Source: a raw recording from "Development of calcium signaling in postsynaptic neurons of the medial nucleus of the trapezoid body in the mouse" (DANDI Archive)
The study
The MNTB is an auditory brainstem relay of glycinergic neurons, each driven by a giant glutamatergic synapse, the calyx of Held. Calcium was imaged in slices from mice aged one day to three weeks, spanning hearing onset (about day 12), while receptor agonists or trains of electrical stimuli were given, to ask how calcium signalling through transmitter receptors changes with age.

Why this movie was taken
It is one of many recordings across ages and agonists, not chosen for what it shows. MNTB slice, male mouse, postnatal day 14; NMDA (agonist of NMDA-type glutamate receptors) applied, though the file was named AMPA when acquired, so the drug is uncertain. Application time and dose are not stored. Widefield GCaMP fluorescence, brighter when calcium rises. Left: fluorescence, fixed contrast, no bleaching correction. Right: smoothed dF/F against the first 40 s, with a rough linear bleaching correction based on the last 40 s; dark grey no change, black -5.4%, white +16.3%. Motion is uncorrected: paired light/dark edges suggest movement, slow darkening of cells may be bleaching, bands or uniform shifts may be optical. 100 frames, about 6 s apart (every second raw frame, binned 4x4), 0 to 594.9 s. Scale and orientation unknown.

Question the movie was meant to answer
Does calcium in MNTB cells at this age change during the recording with agonist application, and if so when and in which cells?

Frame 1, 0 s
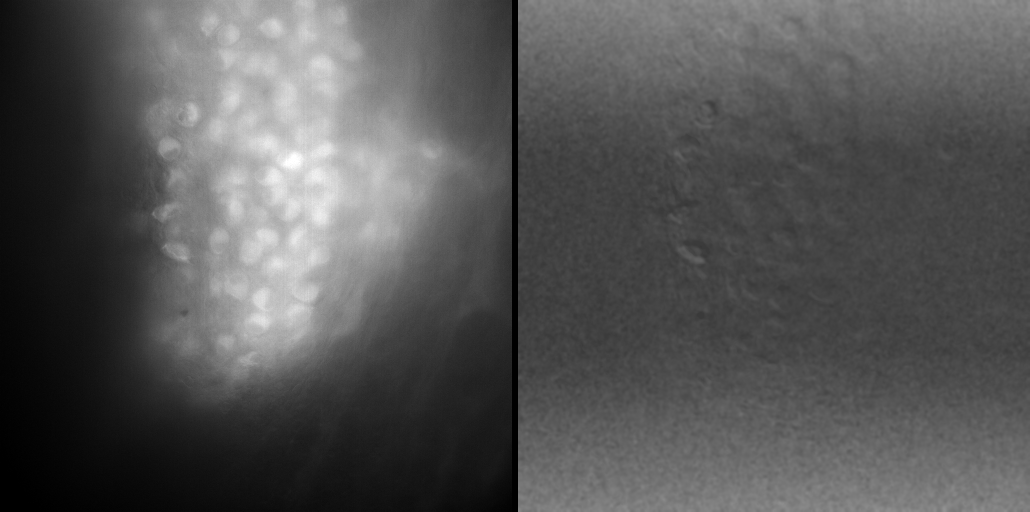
The MNTB principal neurons are resting, about two days after hearing normally begins. Their rounded GCaMP-expressing cell bodies pack the nucleus, over a haze probably from deeper cells and neuropil. A few along one margin are sharper, with bright rims around dimmer centres, as expected when GCaMP stays out of the nucleus.

In the intact brain, a calyx of Held from a globular bushy cell wraps each soma and releases glutamate. Fast AMPA receptors make the neuron fire, and its glycinergic output inhibits targets such as the lateral superior olive, which compares sound between the ears. Calyces are not labelled here. In other work, calcium enters these neurons mainly through AMPA and NMDA receptors and secondarily through voltage-gated channels (PMC3289649); it is then buffered, pumped out or stored.

Bath agonist bypasses the calyx and tests the receptors themselves. Magnesium blocks NMDA receptors at rest, but mature MNTB neurons still use them, mainly with GluN2A and GluN2C subunits (PMC5541344). How far they decline around hearing onset is disputed, so the size of an NMDA response is hard to predict; AMPA would act more by depolarization.

No soma stands out as active: dF/F shows only paired edges from slight movement and broad bands crossing tissue and background alike, probably optical. Brightness differences between cells may reflect expression or depth as much as resting calcium.

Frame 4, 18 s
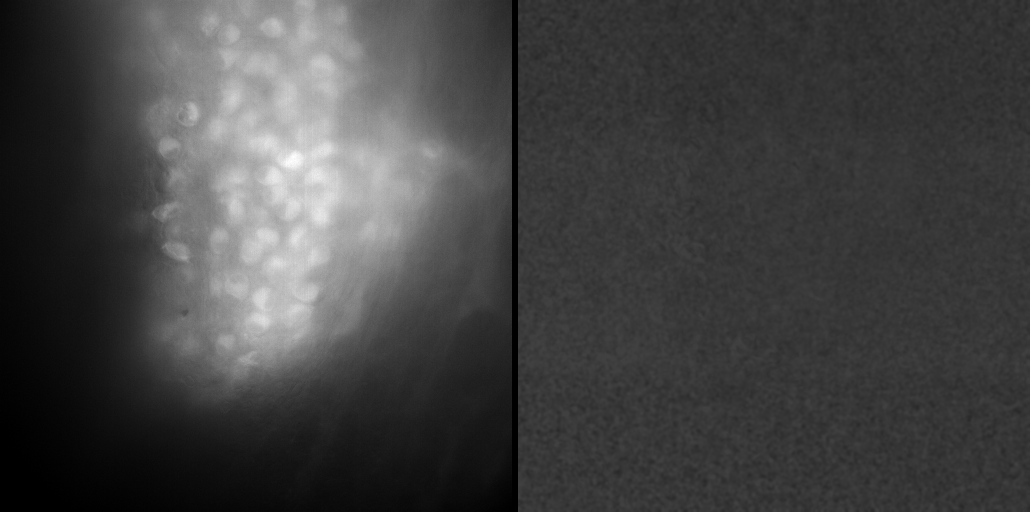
The MNTB neurons stay at rest through 18 s: no soma brightens as a whole, so none shows a sustained calcium rise. The broad bands vanish together from tissue and cell-free background by 18 s, which supports reading them as optical. The paired edges around the marginal cells fade too, but this interval lies inside the dF/F reference period, so the slice is probably just passing through its average baseline position; the cells themselves keep drifting slowly. A value near zero is therefore partly expected, but one cell flaring alone should still stand out.

Quiet is plausible for this preparation. Slicing removes the cochlear drive that reaches the calyces, and in other work MNTB neurons of this age have strong low-voltage-activated potassium currents that hold them near rest and limit firing. Resting calcium is probably kept low by buffers and pumps. Single spikes or brief transients could still be missed with frames 6 s apart. Nothing yet suggests that agonist has reached the cells.

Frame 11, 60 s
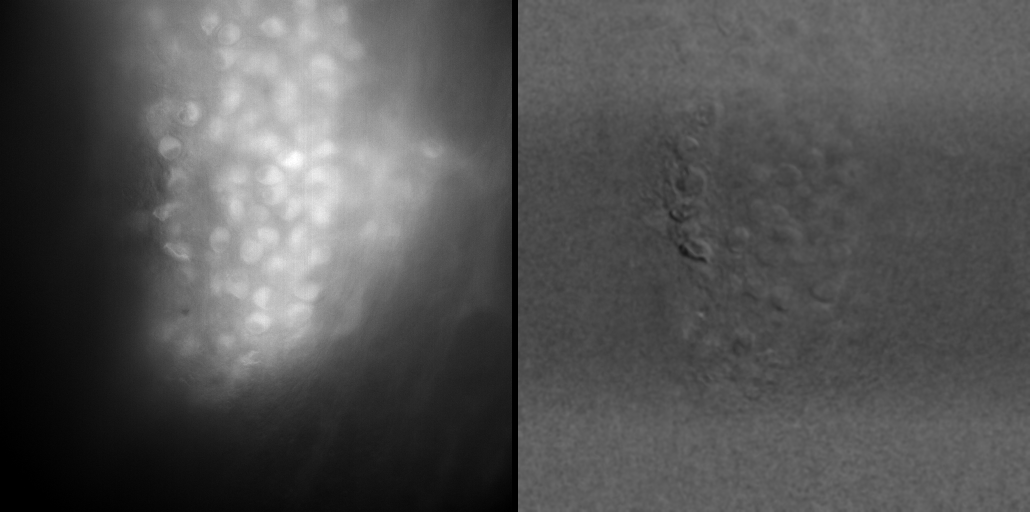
The MNTB neurons still show no convincing calcium rise at 60 s. Both the marginal cells and those deeper in the nucleus gain paired light and dark edges from about 36 s, but no soma brightens across its whole cytoplasm, as GCaMP should if calcium entered through receptors or voltage-gated channels. The edges strengthen steadily and together as the drift continues, so the tissue is probably moving slowly sideways or in depth.

Swelling is another possibility, since agonist-driven sodium and chloride entry can draw water into neurons. However, similar edges were present at the start, and there is no calcium signal alongside them, so passive drift fits better. The bands reverse between 54 and 60 s across cells and empty background alike, too broadly for a neuronal response. Either agonist has not arrived, or any response is too small to separate from this movement.

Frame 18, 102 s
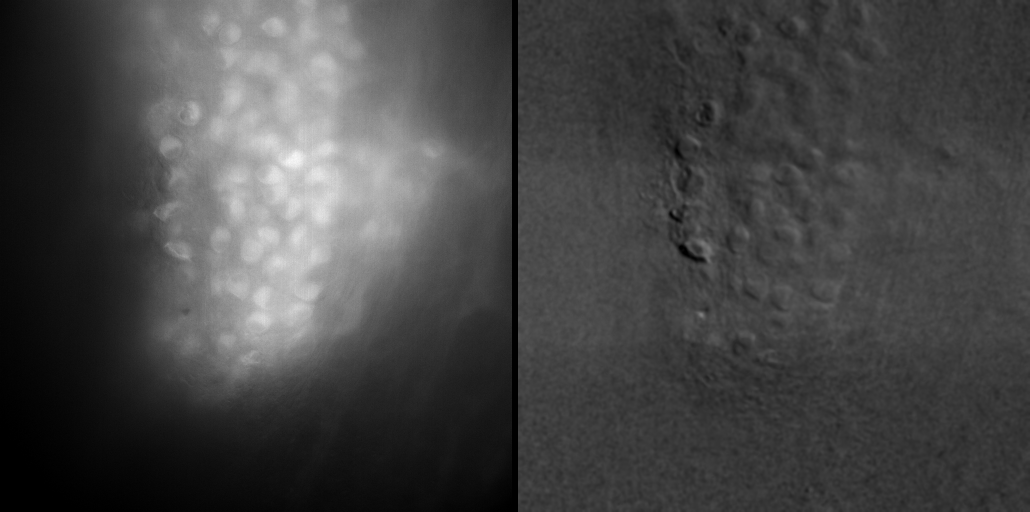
The MNTB neurons still give no clear calcium response by 102 s, and the main change is movement of the tissue around them. The paired edges soften and change orientation at about 84 to 90 s, then strengthen at 96 to 102 s, with dark and light sides aligned similarly across marginal and deeper somata. That fits a shared displacement, so the steady drift I described at 60 s was too simple: the slice moves unevenly. Changing bath flow could do this, possibly during a solution switch, but the movement cannot date drug arrival.

The partial reversal also weakens the swelling idea, since swelling neurons should expand outward and recover slowly. A few deeper somata look slightly paler than their surroundings at 102 s, but this is faint, mixed with edges, and partly present earlier. A small calcium rise there is possible; it would need to persist and fill whole cell bodies to be convincing.

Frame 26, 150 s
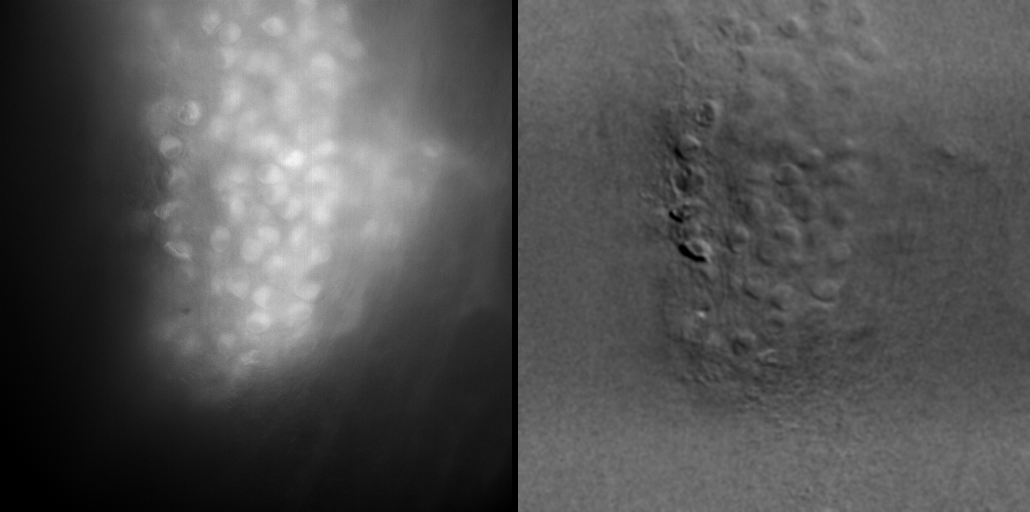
The MNTB neurons are still holding calcium near baseline through 150 s. The deeper somata that looked faintly pale at 102 s keep much the same contrast, with crescent-shaped edges rather than a signal filling the cytoplasm. Across the nucleus, somata and the haze around them fade together at about 2% per minute, as bleaching should make them, and none departs from that course. The small calcium rise I allowed for has therefore not grown, and displacement explains it better. The marginal cells' dark flanks deepen while their opposite sides stay pale, so the slice is still displaced from its baseline position.

The nucleus looks darker than its surroundings at 108 to 126 s and again at 150 s, but this is not a fall in neuronal calcium: cell-free background brightens in those frames and returns to tissue level at 132 and 144 s.

A bath agonist should depolarize many neurons and raise their calcium over seconds to minutes. Its absence suggests that drug has not yet arrived, or that magnesium block, with any developmental decline in NMDA receptors, keps entry too small to see.

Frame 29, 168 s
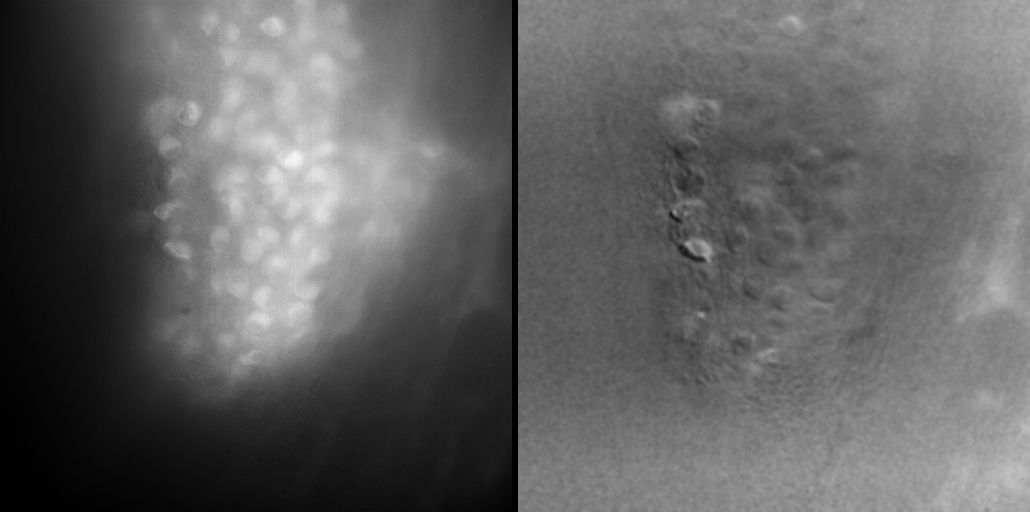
Calcium has probably begun to rise, first in tissue beside the nucleus and then in a few MNTB neurons. The outside tissue brightens faintly at 156 s and clearly by 162 s, when its signal stops at the edge of a rounded, dimmer structure. Following anatomy in this way sets it apart from the earlier bands. It could come from neuropil or neighbouring cells, since the source is not identified.

By 168 s one soma at the far end of the nucleus is pale across its body, as is a hazy patch beside the uppermost marginal cell, probably a defocused cell. A lower marginal cell turns from mostly dark to bright, though movement may contribute there. A diffuse patch deeper in the nucleus appears at 162 s, but most somata remain near baseline.

Agonist may be arriving, which favours my earlier "not yet arrived" explanation. Uneven onset could reflect drug access, receptor number or spike threshold. Persistence or spread would strengthen this.

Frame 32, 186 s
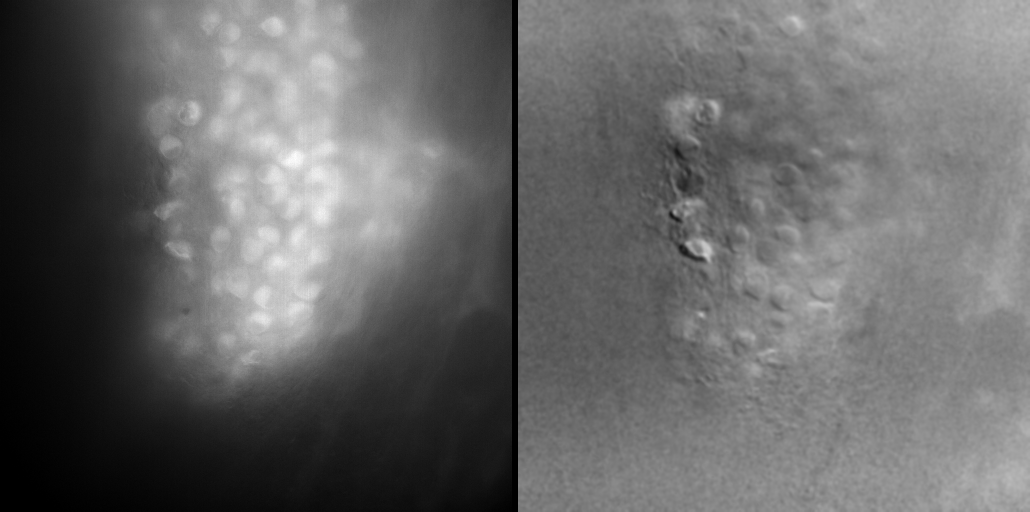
Calcium is now probably rising in a group of MNTB neurons, which supports the onset suggested at 168 s. From 174 s, several deeper somata toward the tapered end of the nucleus become paler across their bodies, as does the haze between them. By 180 to 186 s the change has reached somata nearer the middle, and it stops sharply where the nucleus meets the neighbouring fibre-like tissue. Neither an optical band nor shared movement readily explains that boundary, although paired edges still distort individual cells.

Agonist is probably depolarizing these neurons, with calcium entering through receptors, voltage-gated channels or both. The haze may be neuropil or defocused somata. Neurons farther from the tapered end lag, perhaps because drug reaches them later.

The tissue outside the nucleus jumped earlier, peaks at about 168 to 174 s and has slipped only slightly by 186 s while the nucleus climbs. Its different time course suggests a separate source or earlier drug access. The lower marginal cell, which brightened at 168 s, rises only slowly and keeps its dark flank, so movement still shapes its appearance.

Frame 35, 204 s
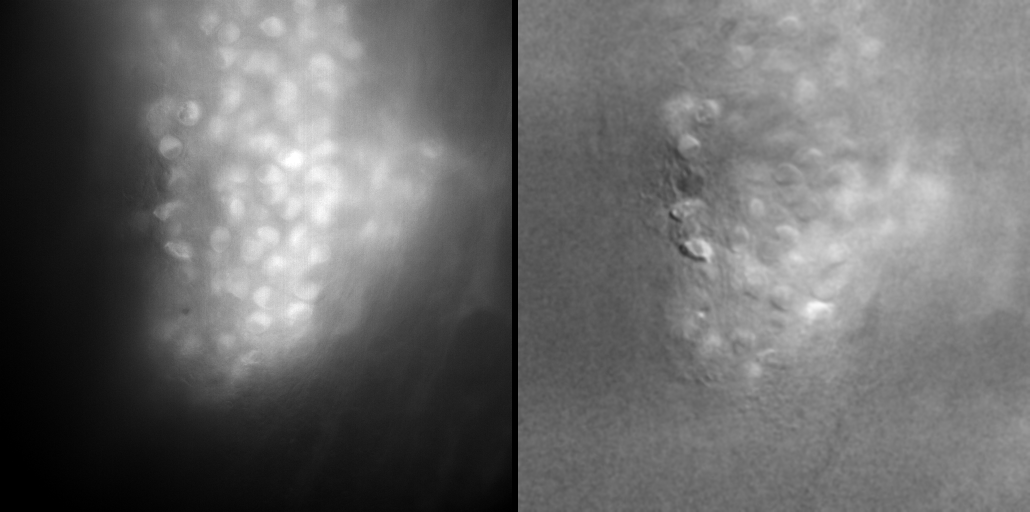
Calcium is now rising more strongly and widely across the MNTB, so the response is building rather than fading. Little changes at 192 s, but by 198 s the deeper somata and the haze between them are paler, and the signal reaches the fluorescent tissue extending from the nucleus on the side away from the marginal cells. At 204 s this flank brightens sharply and one soma near the tapered end flares across much of its body, while the adjoining fibre-like tissue stays dim.

Several somata at the opposite end also brighten at 198 s, as does the second marginal cell, so my suggestion of delay with distance from the tapered end was too simple. Uneven drug access, receptor number or spike threshold could explain the patchwork. The sudden jump probably reflects strong depolarization opening voltage-gated calcium channels, on top of any receptor entry. The flank's haze could be neuropil or deep somata. Most other marginal cells still show mainly displacement edges.

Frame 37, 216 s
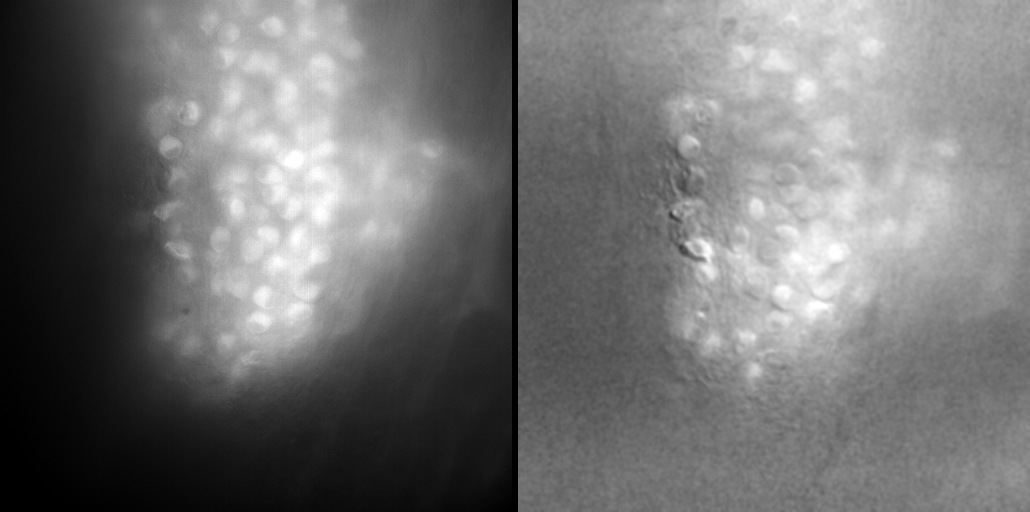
MNTB neurons are now being recruited one after another, and individual cell bodies fill with signal, the calcium evidence that was missing earlier. The soma that flared at 204 s stays bright. By 210 s a nearby soma, a small round one in mid-nucleus and a cell just below the lowest sharp marginal cell have brightened, and at 216 s another soma near the tapered end jumps. These whole-body rises are not paired edges, so movement cannot explain them.

Abrupt onsets at different times suggest that each neuron crosses its own threshold as agonist accumulates, probably opening voltage-gated calcium channels. The first to flare already stands out less from its surroundings, as if a brief burst of entry were settling onto a lasting plateau. Some mid-nucleus somata have risen only with the haze around them, by roughly 10%, and may be held back by potassium conductance or fewer receptors.

Somata at the opposite end also brighten, although the broad glow there spills beyond the nucleus and may be partly optical or scattered light. The flank's haze levels off while a small cell body at its outer edge stands out, so its response is not simply following that of the somata.

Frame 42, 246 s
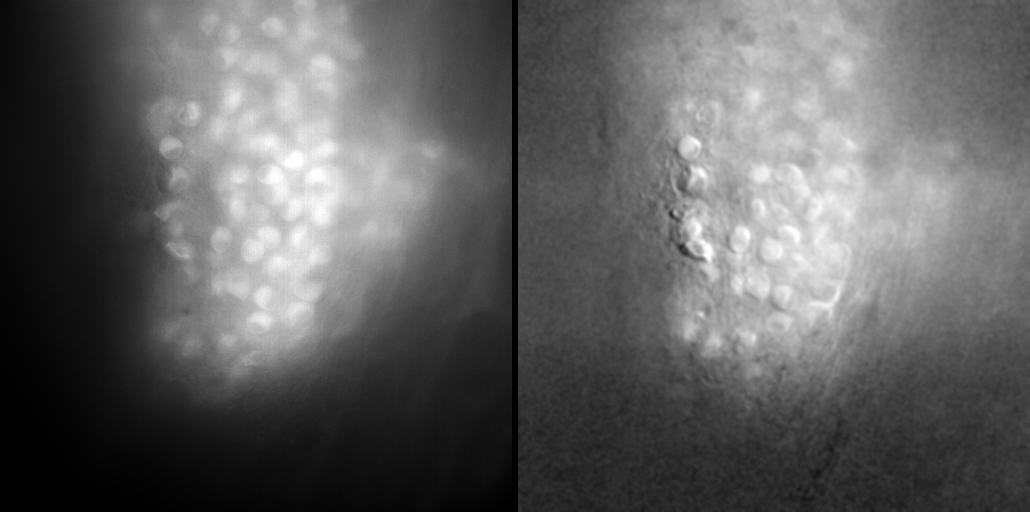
The MNTB response is reaching its peak: new neurons are still joining while the early responders keep most of their calcium signal. The tapered-end somata that flared first drop only from about 20% to 16% above the expected bleaching level by 246 s, and the small round mid-nucleus cell holds nearly level. They stand out less mainly because their neighbours and the haze have risen around them. A neighbouring mid-nucleus soma fills by 234 s and another by 240 to 246 s. The second marginal cell brightens strongly from about 222 to 228 s, the third between 216 and 240 s although edges still distort it, and a small cell just above the lowest marginal one fills by 240 to 246 s.

A short flare followed by a plateau suggests that voltage-gated channels open in a burst and partly inactivate, or receptors partly desensitize, while continuing entry roughly balances extrusion. Later cells probably reach threshold only now, so agonist is likely still present.

New paired streaks in the adjoining fibres, and a bright line edging a tapered-end soma, follow a lateral jump of the tissue at 240 s that distorts individual cells. The opposite end's glow from 228 to 240 s spreads into background and is partly optical. The flank's signal is steady from about 210 s; it only looks brighter when the bands around it darken, at 222 and 246 s.

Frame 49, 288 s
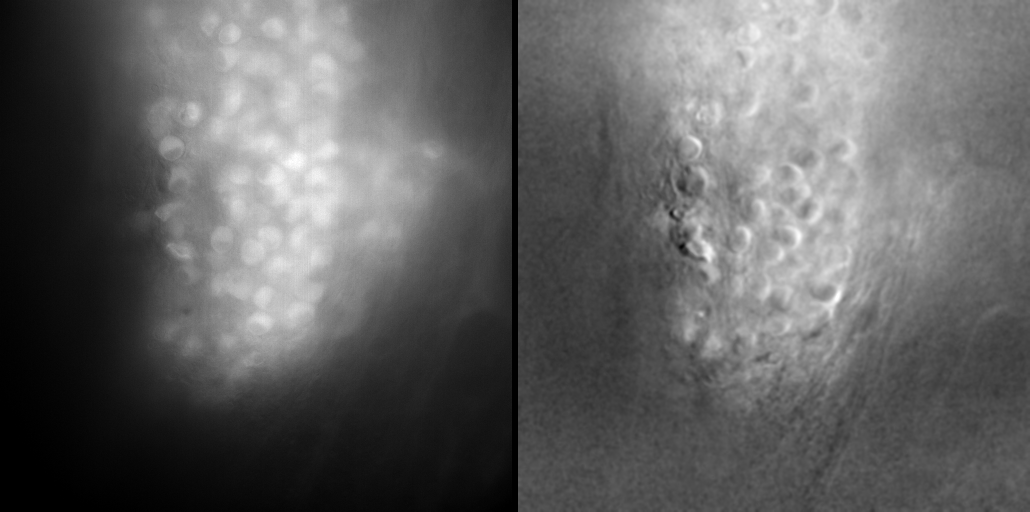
Calcium is now declining across the MNTB, but slowly: at 288 s the nucleus as a whole still holds roughly three quarters or more of its peak rise, reached near 240 s. A few cells toward the end opposite the taper are still bright at 252 to 258 s, partly under a broad optical glow, and stand out less by 264 to 276 s. Mid-nucleus somata lose their contrast with the haze from about 258 s, and the second marginal cell shrinks to a bright rim by 276 to 288 s, yet soma and haze both remain well above baseline. The third marginal cell also fades gradually rather than briefly. No clear new recruitment follows, so a falling drug level is plausible, alongside desensitization, channel inactivation and calcium extrusion.

Movement exaggerates the loss of somatic contrast. Several somata become dark centres with bright crescents on similar sides, the fibre streaks spread, and a soma near the opposite end sharpens in the fluorescence, suggesting a depth shift. Those dark centres therefore need not mean calcium below rest. Defocus moves a soma's light into the gaps between cells but adds little over the whole nucleus, so the persisting overall signal probably means that somata, neuropil or deeper cells still hold raised calcium.

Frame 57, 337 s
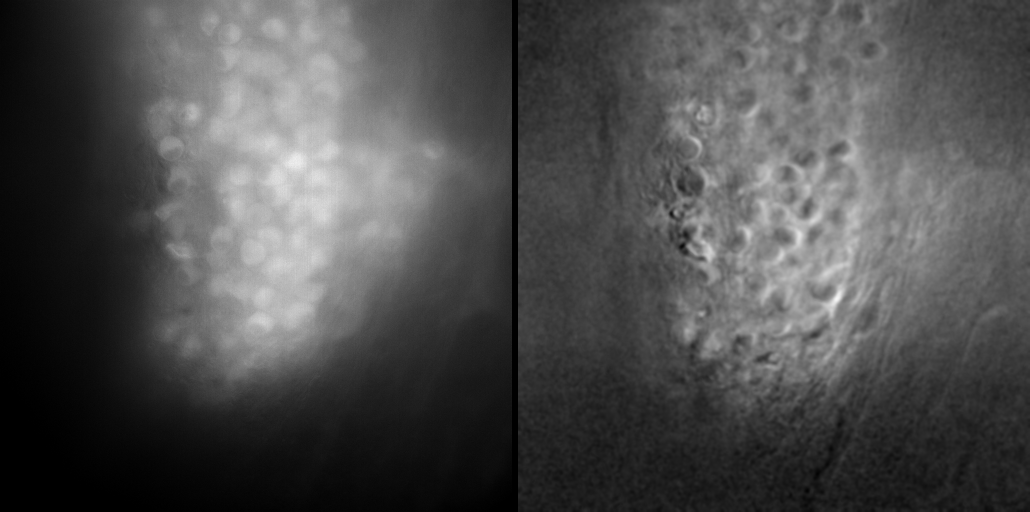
The MNTB is part-way through recovery: calcium keeps falling with no new recruitment, but at 337 s the nucleus still holds between half and two thirds of its peak rise. The second marginal cell fades gradually from a pale body to little more than a bright rim, and somata toward the end opposite the taper change from faint bodies to dark centres. This slow decline fits calcium extrusion only modestly outpacing entry as drug washes out or receptors desensitize, though movement and bleaching add to the loss of somatic contrast.

The haze between somata and the flanking tissue stay above the surroundings even as the ends of the field darken at 330 to 337 s, a shift shared with cell-free background. Some of that haze is light from blurred somata, so it cannot be assigned to neuropil alone, but its total shows that calcium in the nucleus is still raised.

A few somata at that end now have pale rims around most of the circumference, which sideways movement alone would not produce. Neighbouring parts of the nucleus also shift by different amounts, so the tissue is deforming and losing focus rather than sliding as one piece. Agonist-driven swelling could do this, but the sharpest marginal soma widens by well under a tenth, too little to separate swelling from blur.

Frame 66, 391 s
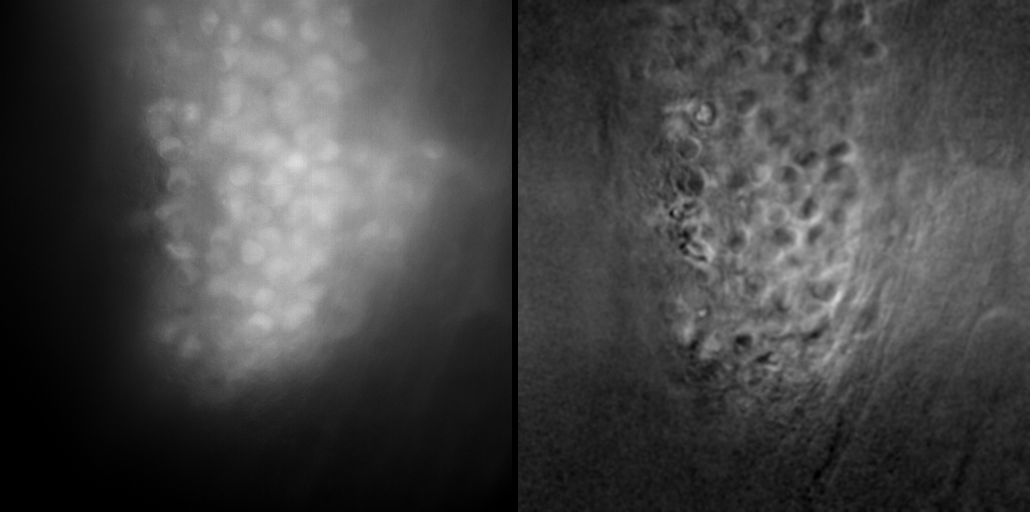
The MNTB neurons are still recovering: no soma fills with new signal through 391 s and no earlier responder flares again, but the nucleus as a whole keeps a third to a half of its peak rise. The second marginal cell dims further, its body now little brighter than nearby tissue inside a thin rim. The haze between somata also loses contrast with tissue outside the nucleus by 373 to 385 s, yet stays above cell-free background. Calcium therefore seems to be returning to rest over minutes, too slowly for extrusion of a single brief load, so some entry probably continues while drug remains.

The dark-centred somata barely change, and their rims stay about the same size, which gives no support for progressive swelling. A lasting focus shift plus bleaching explains them better than calcium below rest. The overall brightening at 349 to 361 s and the dark bands at 391 s cross tissue and background alike, so neither is neuronal. Without a second response, drug washout and receptor desensitization remain indistinguishable.

